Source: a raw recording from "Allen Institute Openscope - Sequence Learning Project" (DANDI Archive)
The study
Head-fixed mice on a running wheel passively watch three 2 s natural movie clips (A, B, C) while two-photon microscopy images four visual cortical areas at two depths each. Random-order sessions come before and after training on fixed A-B-C. The study asks whether cortical neurons come to predict a learned sequence, and whether this is common to several areas.

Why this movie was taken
It is one of many recordings, not chosen for its content: a random-order session after 3 recorded training sessions, 22 min in. Awake male mouse 683238, 103 days, Cux2-CreERT2;Camk2a-tTA;Ai93; V1, 161 µm deep. GCaMP6f in upper-layer excitatory neurons brightens when a cell fires. Left: fluorescence, fixed contrast. Right: same field as dF/F, 0% black to +55% white, against each pixel's median in this clip, so steady brightness does not show; flickering speckle is noise. 142 frames, about 0.42 s apart, 0-59.32 s; 4 raw frames averaged, motion-corrected, smoothed; 1.19 µm per pixel. Recorded speed 0 throughout. Stimuli, 2 s each from -1.2 s: A B B A C A A A A C B B grey B B B A A A A C grey grey C C A grey C grey A grey (last at 58.9 s).

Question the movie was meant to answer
Which cells, if any, change brightness, when, and is there any relation to the clips or grey screen?

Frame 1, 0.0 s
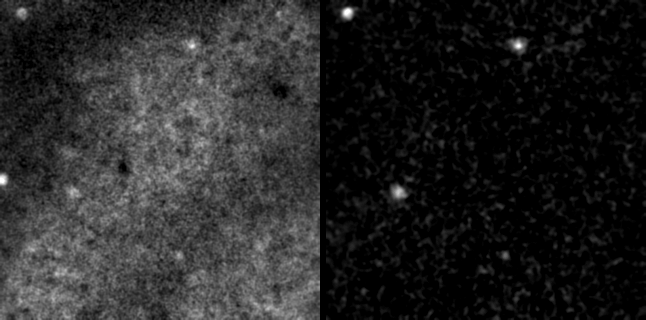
Layer 2/3 excitatory neurons of primary visual cortex are being watched here in an awake, stationary mouse. Their cell bodies sit in a felt of dendrites and axons, the neuropil, which accounts for most of the diffuse, mottled GCaMP6f signal; the small dark holes are probably vessels in cross-section. When a cell fires, calcium enters and GCaMP6f brightens within a fraction of a second, then fades over roughly a second, so each flash is a slow, smeared report of a burst of spikes. In other work, upper-layer V1 cells fire sparsely, each driven by particular features in its patch of the visual field. The random-order clips should show whether cells follow a clip's content, or whether training on A-B-C left any expectation behind.

Clip A has been on for 1.2 s, and a sparse group is active: three well-separated cells stand clearly above their own medians in dF/F, with a fourth candidate, much weaker, further from them. The rest of the population is silent to within noise. A bright cell at the field's edge has no dF/F counterpart, so it is near its usual level, perhaps with high resting calcium or heavy expression. One frame cannot tell whether clip A drives the active cells or they fired spontaneously.

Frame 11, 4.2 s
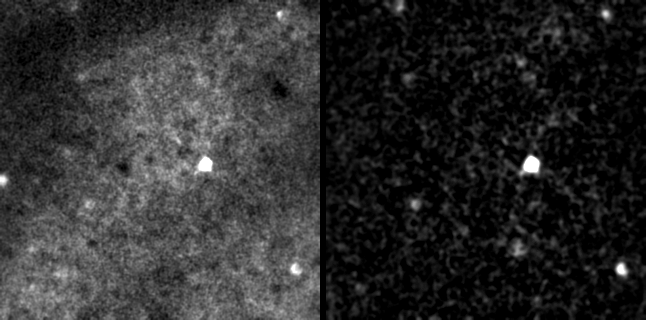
The active set turns over completely as clip A gives way to two showings of B. The three cells active at the start fade to near baseline by about 0.8 s, as expected when spiking stops and calcium is cleared, and none is clearly active through B. One central neuron fires strongly 1.3 s into the first B (2.1 s) and is still saturated at 2.5 s, when an upper-left neuron also fires. The central cell fades to a weak residue by 3.8 s, then saturates again at 4.2 s, 1.4 s into the second B. That similar delay suggests a feature in a particular part of clip B drives it, though two repeats cannot exclude chance.

Other cells precede it. At 3.8 s, 1.0 s into the second B, a left-of-centre, a top-right and a top-edge neuron are strongly active, and all are fading by 4.2 s. The left-of-centre cell was weakly raised in the first B, the top-right one hardly at all. The neuron near the lower right corner is faint in the first B but strong in the second, so reliability differs between cells. The faint diffuse signal is slightly higher in both Bs too, possibly from shared neuropil input. Because B follows both A and B here, the central cell's repeat fits clip content better than expectation of an A-to-B transition.

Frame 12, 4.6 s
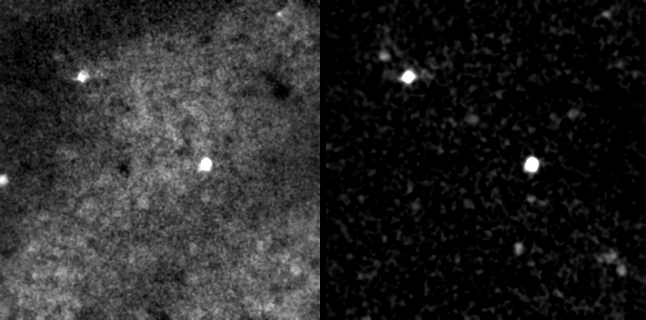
The upper-left neuron fires late in clip B for the second time: only weakly raised at 4.2 s, it is now strongly active 1.8 s in, as it was at 2.5 s, 1.7 s into the first B. Calcium must have entered it within about 0.4 s, so it probably fired a short burst each time. A late feature of B is the simplest drive. What actually comes next differs, B the first time and A at 4.8 s now. C is the trained successor of B, so a learned expectation of C near the end of B would look the same and cannot be excluded.

The central neuron stays bright, although the display is clipped, so it may still be spiking or just clearing a large calcium load. The lower-right neuron falls to a faint residue, the top-right one dims too, and the left-of-centre cell returns to near baseline, all consistent with brief firing that has stopped. These staggered rises and falls suggest that different cells respond to different moments of the clip, rather than the population firing together.

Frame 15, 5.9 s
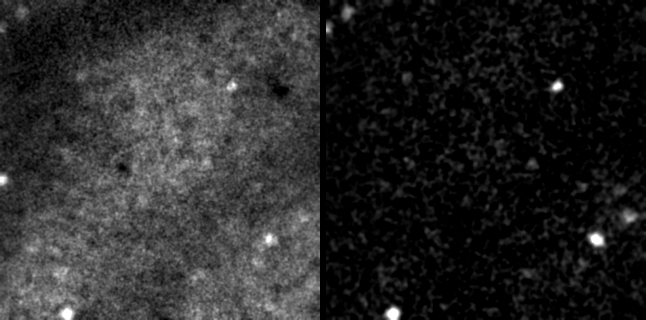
The active set turns over again as clip A replaces B at 4.8 s. The central and upper-left neurons have evidently stopped their strong firing: both dim by 5.0 s, though the central display is still nearly clipped, and reach baseline by about 5.9 s, the gradual fall expected as calcium is cleared and GCaMP6f unbinds it. A neuron below centre, silent at 4.6 s, appears at 5.0 s, only 0.2 s into A, and is gone by 5.9 s. An early feature of A or its onset could drive it, but so could late B content, given visual and indicator delay. A fainter cell beside it, raised late in B, has already faded.

Clip A's later cells then come on in steps. The right-edge neuron is already raised at 5.5 s and dimming by 5.9 s, while the bottom-edge and upper-right neurons keep climbing, and one in the lower right jumps from nothing within 0.4 s. None of the strong cells at 5.9 s, 1.1 s in, is one of the three seen 1.2 s into the first A; of those, only the corner cell is moderately raised. Either A's response varies from showing to showing or those cells come on a little later. The central cell's silence so far in A supports its preference for B.

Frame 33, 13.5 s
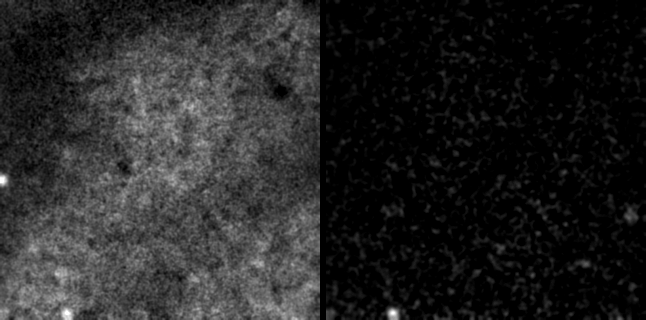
The same neurons return each time clip A is shown, in a similar order, strengthening the case that A's content drives them. The cell below centre seen at 5.0 s reappears 0.5 s into the A that follows C (9.3 s) and 0.2 s into the third A of that run (13.0 s), so early A content is its likely drive. The bottom-edge neuron saturates 0.9-1.1 s into three showings (5.9, 9.7, 11.8 s) and is raised again now, 0.7 s in. The right-edge cell is active at about 0.6-1.1 s, and the lower-right neuron is strongest near 1.1-1.4 s, with a close neighbour firing beside it at 11.8 s. A late group follows: at 6.3 s, 1.5 s in, a lower-centre neuron saturates while the upper-right, corner and upper-middle cells are raised. The upper-right cell is strong again at 10.5 s, 1.7 s in. Different moments of A probably recruit each cell in turn.

Clip C (6.8-8.8 s) engages another set. A second upper-right neuron, close to the large vessel, saturates 0.8 s in (7.6 s) and is fading by 8.4 s, as a pair of cells toward the right edge comes on. The central B cell is silent in these A showings beyond its fading residue, giving no sign of anticipated B.

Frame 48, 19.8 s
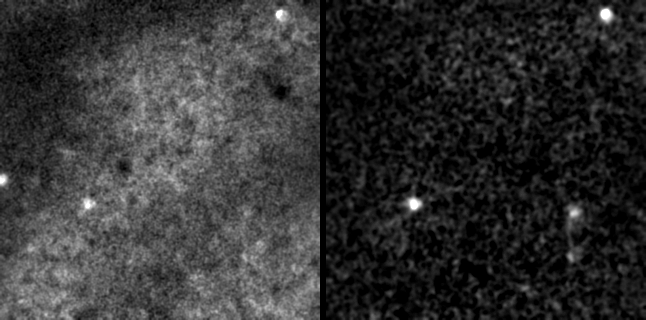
Each clip again recruits its own sparse set. As A repeats, the bottom-edge neuron saturates at 13.9 s, fades by 14.3 s and fires again at 15.6 s, 0.8 s into the fourth A. Repetition has therefore not silenced it. The early cell below centre returns 0.3 s into that A (15.1 s). Two neighbouring lower-right neurons then fire in turn, one by 0.8 s and the other saturating at 1.2 s, when the corner cell of the late group is also raised.

At the switch to C (16.8 s) only a bottom-edge residue remains. C's upper-right neuron fires strongly at 17.7 s, 0.9 s in, as it did 0.8 s into the earlier C. By 18.5 s, 1.7 s in, the pair toward the right edge is raised again, so late C content probably drives it. A cell just beside the central B neuron is raised with it.

One second into B, the left-of-centre and top-right neurons are both strongly active, matching 3.8 s in the second B. The top-right one was briefly raised late in C but had returned almost to baseline by 19.4 s, so this burst begins within B. The central B cell is silent, though its earlier responses came slightly later in the clip. The diffuse signal is higher, as in earlier Bs, consistent with shared neuropil input.

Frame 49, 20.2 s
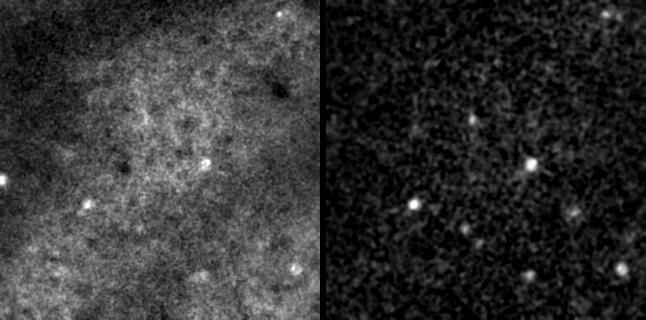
The central neuron fires again at the same moment of clip B, making content-locked drive the best explanation. It was silent 1.0 s into this B and is strongly active at 1.4 s, matching its bright times of about 1.3 and 1.4 s in the first two Bs. Those followed A and B, while this one follows C, so the preceding clip does not appear to gate the response. That argues against a learned A-to-B expectation as a requirement, although three showings cannot rule out modulation by it. Its silence in the last frame was therefore timing, not a failed response.

The neuron near the lower right corner comes on alongside it, as in the second B, and several weaker cells below and above centre also rise. The left-of-centre neuron stays bright, while the top-right one drops sharply, so its burst has probably ended. In the lower right half, a cell and a smaller spot that came on together at 19.8 s, joined by a faint streak, also fade. They lie well apart from the pair seen in C, and may be one neuron and its process.

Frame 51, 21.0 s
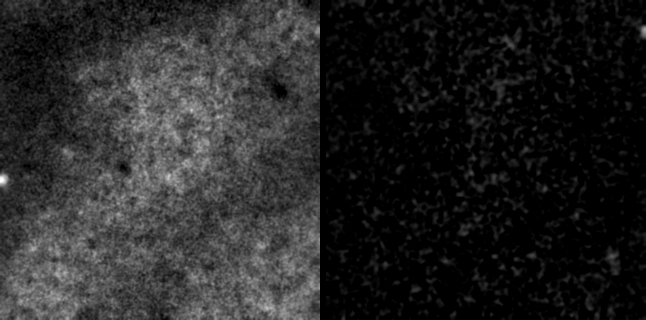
Late B content again recruits a neuron in the upper left, apparently the cell that fired at 2.5 and 4.6 s. It is raised at 20.6 s, 1.8 s into B, the same phase as before, though more weakly, and is back to background by 21.0 s. With three late-B responses in three Bs, clip content is its likely drive.

The central and left-of-centre neurons have stopped their strong firing: both dim sharply by 20.6 s and are gone at 21.0 s, consistent with calcium clearance. The lower-right neuron is near background.

At 21.0 s, 0.2 s into the next B, the population is nearly silent and the diffuse signal drops, so shared neuropil input has probably fallen too. Only a partly cropped cell at the upper right edge is raised; late B, new B onset or spontaneous firing could explain it. The below-centre cell, which has appeared 0.2-0.5 s into clip A, stays silent at the matching delay after B, which fits early A content rather than a delayed response to late B.

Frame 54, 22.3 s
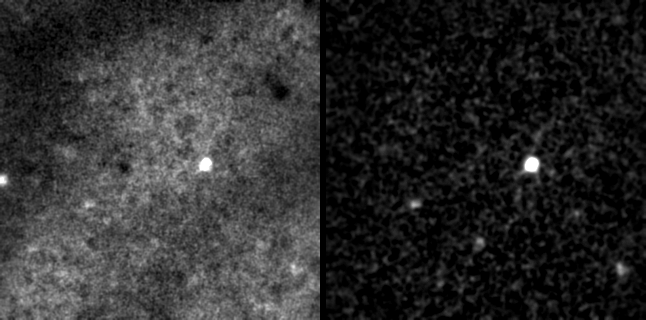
Clip B's sequence of active cells repeats within a second consecutive B, so the order is reproducible. The left-of-centre neuron is weakly raised 0.7 s in, strong at 1.1 s and fading by 1.5 s. The central neuron, undetectable at 1.1 s, then jumps to saturation by 1.5 s, its fourth response in four Bs near this phase. Immediate repetition has not abolished it. A faint streak running up and right from its soma may be a dendrite filling with calcium as spikes invade it.

The top-right neuron also returns at 1.1 s and is gone by 1.5 s. It was bright near this phase of the two preceding Bs, so B content is its likely drive, although it barely responded in the first. The neuron near the lower right corner is raised at 1.1 s and persists moderately, while a cell below centre joins weakly. The cropped edge cell is silent by 0.7 s, consistent with a brief burst.

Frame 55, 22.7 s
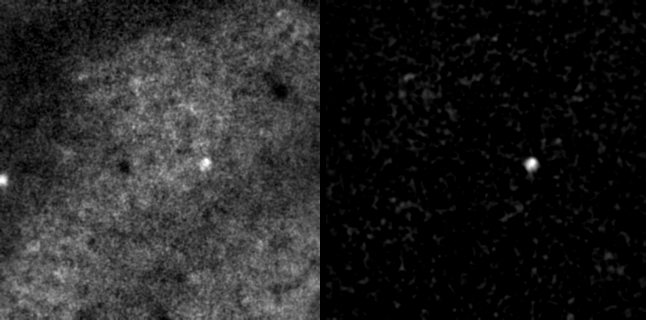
The response to clip B is ending while B is still on: at 1.9 s, 0.1 s before the grey screen, only the central neuron remains clearly active. Its soma falls from display saturation to a smaller, graded signal, so its main burst has probably passed and GCaMP6f is reporting calcium clearance, though a few more spikes cannot be excluded. The possible dendritic streak has disappeared before the soma signal, as expected if a thin process clears calcium faster, although so faint a streak may simply have sunk into noise.

The left-of-centre and below-centre neurons return to background, and the lower-right one is barely above it. The upper-left neuron seen late in all three earlier Bs shows at most a faint rise, so its response is weakening or unreliable. The diffuse signal also drops, probably because shared neuropil activity has fallen. Since grey has not yet begun, its onset cannot explain these declines.

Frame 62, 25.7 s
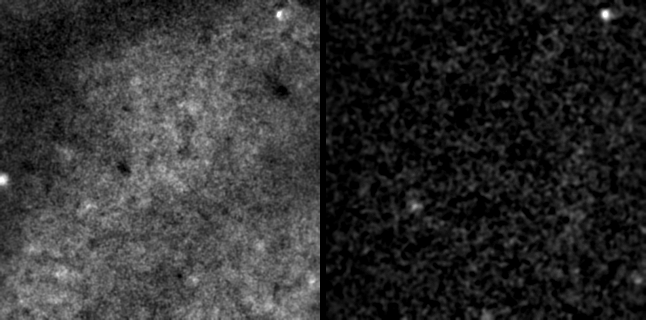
The cortex falls almost silent through the grey screen, then starts clip B's sequence again, so this activity does not need a preceding clip. The central neuron keeps fading into grey and is at background by 23.6 s, which fits calcium clearance with no further burst. No strong cell fires in the grey frames. A faint spot below centre at 24.4 s and another at the upper-left edge at 24.8 s each appear briefly, probably weak spontaneous activity if real.

The top-right neuron, silent 0.4 s into B, is strongly active at 0.9 s. This fourth response near this phase, with a clean onset within the clip, makes B content its likely drive. The left-of-centre neuron is weakly raised, matching its early rise in the last B, while the lower-right and central cells are still silent; for the central one that is expected before about 1.3 s.

The diffuse signal, lowest early in grey, is already higher by 24.4 s, before B begins. My link between this signal and B is therefore weaker: brain state or slight tissue movement could contribute.

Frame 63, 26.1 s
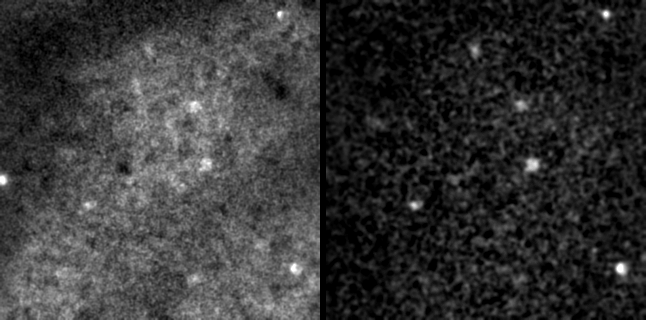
Clip B alone is enough to bring on the central neuron: silent 0.9 s into this B, it is clearly active at 1.3 s, its fifth response in five Bs. Those Bs followed A, B, C and now grey, so the cell needs no particular preceding clip. Its signal is below display saturation, unlike in the last B, but sampling near onset could explain that, so weaker drive after grey cannot be inferred.

The lower-right neuron jumps from background to saturation alongside it, implying a strong burst within about 0.4 s. It has come on late in every B, though only faintly in the first, so B content probably drives it too.

The left-of-centre neuron strengthens slightly, while the top-right one dims, consistent with a burst that is ending. A cell above centre and another farther up join moderately. Clip B's staggered recruitment is thus largely repeating.

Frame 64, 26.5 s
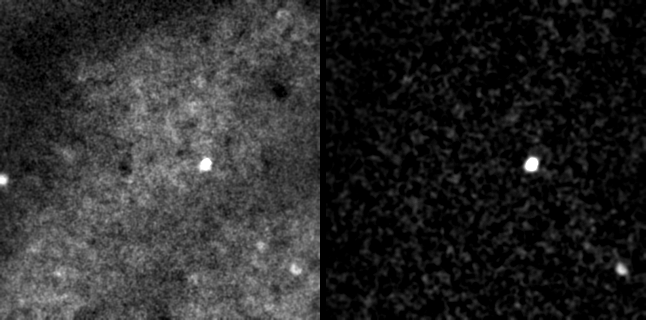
The central neuron keeps firing after its partners have stopped, so clip B's sequence has narrowed to essentially one strong cell. At 1.7 s into B its soma rises from a graded signal to display saturation, meaning calcium was still accumulating after 1.3 s, so the last frame caught it near onset. This response after grey is therefore not evidently weaker than earlier ones, though clipping hides the true peak.

The lower-right neuron has dropped from saturation to a moderate signal, as expected if its burst was brief and GCaMP6f is now reporting calcium clearance. The left-of-centre, top-right and two upper cells return to near background. Opposite changes in different cells argue against tissue movement or a field-wide brightness shift, although the diffuse signal does fall, as it did late in earlier Bs.

The upper-left neuron is not detectable, although it was saturated at this same phase of the first B. Its other responses came about 0.1 s later, so this may be a late or missed response.

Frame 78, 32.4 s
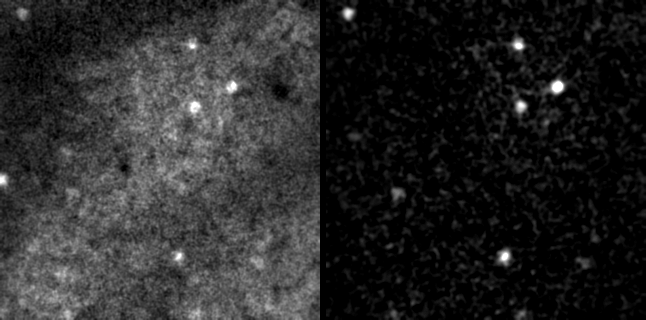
Repeated clip B keeps the central neuron's response locked to content. It falls from saturation to near background by 27.3 s, 0.5 s into the next B, then is strong from 28.2 to 28.6 s (1.4-1.8 s in) and again at 30.3 s (1.5 s into the third consecutive B): seven responses in seven Bs. The top-right neuron is already strong by 0.5-0.6 s in both showings and saturates at 1.0-1.1 s, its usual peak, so its burst seems to begin earlier here. The left-of-centre neuron returns at 1.0-1.1 s. The lower-right neuron rises to a moderate level at 28.2 s but stays weak in the third B, so its output is variable or adapting. The upper-left neuron fires at 28.6 and 30.7 s, strengthening late B content as its drive.

Clip A (from 30.8 s) replaces this set. At 0.8 s the bottom-edge neuron is weaker than usual and the right-edge cell is missing. The corner and lower-right cells are up by 1.2 s. By 1.6 s, five scattered neurons are strongly active while the central cell is silent. Most of these five fired late in earlier As, so late A content is their likely drive, though so full a group suggests a stronger response than usual.

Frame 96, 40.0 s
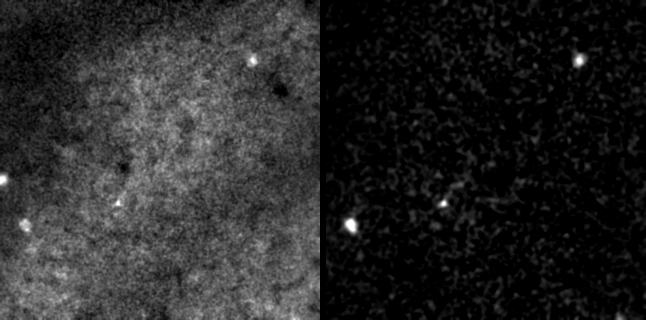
Clip A recruits V1 neurons at their usual phases through a run of four, but some respond less as the run goes on. A cell near the bottom edge is active 0.4 s into the second A (33.2 s). The main bottom-edge neuron fires 0.9-1.1 s into the second, third and fourth (33.7, 35.8, 37.9 s), slightly weaker in the last. The corner cell leads the late group each time (34.1, 36.2, 38.3 s), joined at 38.3 s by a neuron beside B's left-of-centre cell. The lower-right A neuron, by contrast, is strong at 34.1 s and weak in the next two showings, and the right-edge cell is barely raised. A loss confined to certain cells suggests cell-specific adaptation or chance variation rather than a general fall in responsiveness. The diffuse signal reaches its lowest level at 38.3 s while the corner cell is firing, so it does not simply mirror the somata.

Clip C then switches on different neurons: C's upper-right cell saturates by 0.7 s and a left cell joins at 1.2 s. The first fired in both earlier Cs, the left one in neither. A small spot with a faint tail below centre may be a dendrite or a partly sectioned cell. The central B neuron stays silent throughout.

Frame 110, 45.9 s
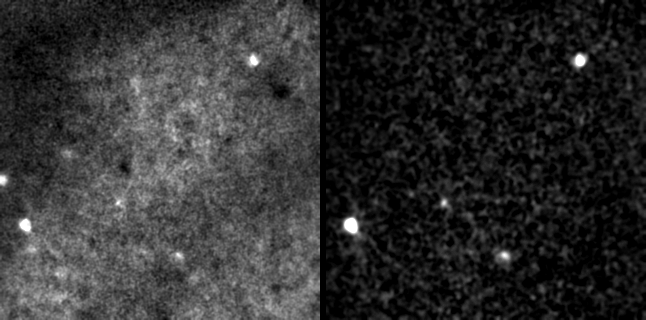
Clip C brings back the set of neurons it recruited last time, in the same order, so C's content is now their likely drive. As the earlier C ended, its upper-right and left cells faded while the right-side neuron rose weakly (40.4 s), and all were at baseline by 40.8 s. In the new C the upper-right cell is saturated by 0.6 s (45.4 s), and at 1.1 s the left one has joined it, with the small spot below centre more weakly, matching 40.0 s. The earlier C followed A and this one follows grey, so no particular preceding clip seems necessary. The lower-centre neuron that fired late in some As is raised too; it was absent at 40.0 s, so its response to C is less certain.

During the two grey screens the somata are nearly silent. A pair of small spots at lower right, one with a thin streak, brightens at 42.1 s and reappears, weaker, 0.2 s into C, but is absent at 43.8 s. They are probably dendrites, perhaps of one neuron outside the plane. A small cell left of centre flashes alone at 42.5 s, deep in grey. Such isolated events without a clip suggest spontaneous activity.

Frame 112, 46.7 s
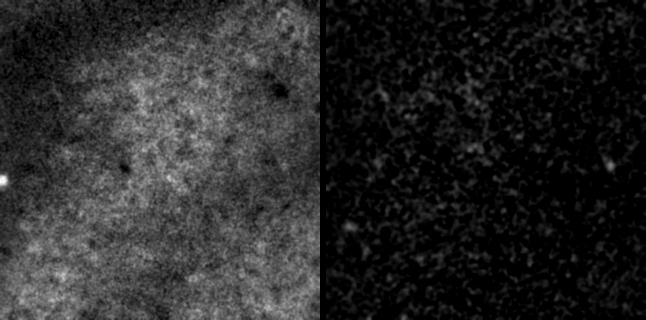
Clip C's first set of neurons stops firing while the clip is still on, so each probably answers a brief part of it. The upper-right neuron falls from display saturation to a trace by 46.3 s, and the lower-centre neuron is already at background. The left neuron is still clipped in dF/F then, but its raw fluorescence has dimmed, and only a weak residue remains at 46.7 s. It probably came on later than the upper-right one, carried a larger calcium load or fired slightly longer. The small spot below centre also fades away over this interval.

As they fade, a neuron toward the right edge becomes moderately raised at 46.3 s, 1.5 s into C, then weakens by 46.7 s. It is at the place of the cell raised 1.6-1.7 s into all three earlier Cs, so this is another early-to-late handover and late C content is its likely drive. The second member of that pair, always fainter, is not clearly visible. With C still showing until 46.8 s, clip offset cannot explain the declines.

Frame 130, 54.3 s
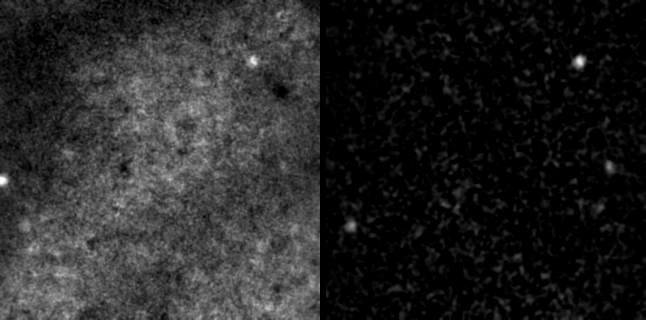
Clip C recruits its early neurons again in two more showings, strengthening the case that its content drives them. The upper-right neuron is saturated by 0.5-0.6 s in both. At 48.0 s, 1.1 s into C, the left one has joined strongly and the small spot below centre is raised, as at 40.0 and 45.9 s. Immediate repetition has not abolished the response. At 53.9 s, 1.0 s into the C after grey, the same three are active with the lower-centre neuron, and a faint streak runs between it and the spot. That neuron joined in both Cs that followed grey but not in the others, which might be history dependence or chance. The right-side cell follows late in each C (48.4, 54.3 s), while the upper-right one lasts longer than at 46.3 s: the identity of the responders repeats better than their exact timing.

Between these showings, all are at background by 49.2 s. In A, the corner cell fires moderately at 50.1 s and an upper-right one weakly at 50.5 s, but the bottom-edge, right-edge and lower-right neurons are all silent. Grey is quiet apart from a small cell at lower centre, distinct from the C-responsive one, that brightens with a few faint spots at 52.6 s, 0.3 s before C. It probably fired spontaneously.

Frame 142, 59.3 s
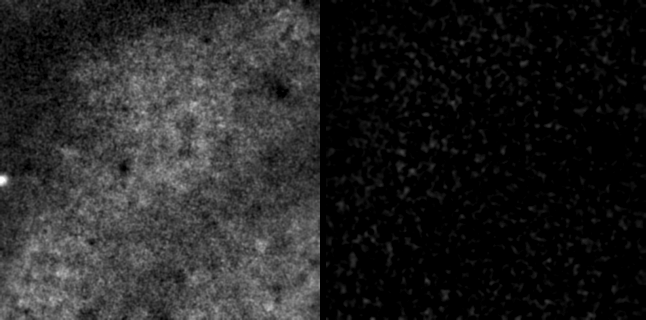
Late clip A recruits its scattered group strongly again, while A's mid-clip cells stay silent. The C cells fall to background by 55.1 s and the somata stay near silent through grey. Two cells near the bottom of the field brighten 0.3 s into A (57.2 s); the lower one appeared at this phase in many earlier As. At 57.6 s, 0.8 s in, nothing clear is active, and the bottom-edge, right-edge and lower-right neurons never come on. At 1.2 s the upper-middle cell, the corner cell and the one beside B's left-of-centre neuron fire, and by 58.5 s, 1.6 s in, the upper-right cell has joined. This overlaps with the group at 32.4 s, and the first three were also active 1.2 s into the first A.

A's response has therefore not simply shrunk: the mid-clip cells have dropped out over the minute while the late group persists. Cell-specific adaptation or chance variation fits better than a general fall in responsiveness. A small lower-centre cell flashes at the switch to grey (58.9 s), and by 59.3 s every cell is at background.

Overall, sparse neurons follow clip content with variable reliability, and this minute gives no clear sign of learned A-B-C prediction.

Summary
Upper-layer excitatory neurons of V1 fire sparsely, with a few at a time turning visual input into brief calcium rises that GCaMP6f reports and that fade within about a second. In this stationary mouse, each clip recruited its own small, staggered set. In B, a left-of-centre neuron was raised near 1 s in all seven showings (weakly in the first), and a central neuron then fired in all seven, 1.3-1.8 s in (2.1, 4.2, 20.2, 22.3, 26.5, 28.6, 30.3 s). A top-right neuron joined in six and an upper-left one fired late in five. Clip A recruited a cell below centre at 0.2-0.5 s (5.0, 9.3, 15.1 s), a bottom-edge neuron near 1 s in nine consecutive showings from 5.9 to 37.9 s but not in the last two, and a scattered late group (0.0, 6.3, 32.4, 58.5 s). Clip C drove an upper-right neuron in all six showings (7.6, 17.7, 39.5, 45.4, 48.0, 53.9 s), a left neuron in the last four, and a right-side cell late in all six. Grey was nearly silent. Timing was mostly stable while strength varied, as reported for V1 responses to natural movies (PMC8397750).

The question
The movie answers this well for clip content. The central neuron follows B in seven of seven showings and, apart from decay just after B, never rises in A, C or grey. The C neuron by the vessel follows C in six of six. A's cells are less reliable. Cells at the matching places in two other recordings of this mouse, two days earlier and five days later, prefer the same clips: the central one fires about 1.3-1.7 s into most Bs, the C neuron in most Cs. Grey mostly coincides with silence, with isolated exceptions (42.1, 42.5, 52.6 s). The central cell responded after A, B, C and grey, so it needs no particular predecessor. Learned prediction is not properly tested: this minute contains one A-to-B transition and no B-to-C, and there is no pre-training comparison.

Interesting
1. A's mid-clip cells faded over the minute while its late cells did not. The right-edge and lower-right neurons weakened from about 31 s and the bottom-edge one was lost in the last two As (48.9, 56.9 s), but the late group was strong at 58.5 s. The field stayed in focus, so cell-specific adaptation or chance variation is likelier than drift of the plane. Conversely, C's left neuron was silent in the first two Cs. Confidence is moderate; more repeats with pupil and eye tracking would test it.

2. Small spots, 7-8 µm across against 10-13 µm for most somata, brighten with thin tails: one below centre during C (40.0, 45.9, 48.0, 53.9 s) and a pair in grey (42.1 s). During B at 19.8 s a cell and a smaller spot also seem joined by a faint streak. These could be dendrites, some of neurons outside the plane. Confidence is moderate; a z-stack or sparse labelling with faster imaging would test it.

3. The diffuse signal is highest in the middle of B and falls late in B or early in grey, but also rises before B (24.4 s), and is lowest at 38.3 s while an A cell fires. It could be shared neuropil input, arousal or slight axial movement. Confidence is low; record pupil size and a calcium-independent reference label.

4. The left-edge cell stays bright in raw fluorescence throughout without matching dF/F, and is still bright in the recordings two days earlier and five days later, so it is not a cell in brief distress. Heavy expression, high resting calcium or long-standing poor health remain possible; check for indicator in the nucleus or record from it electrically.

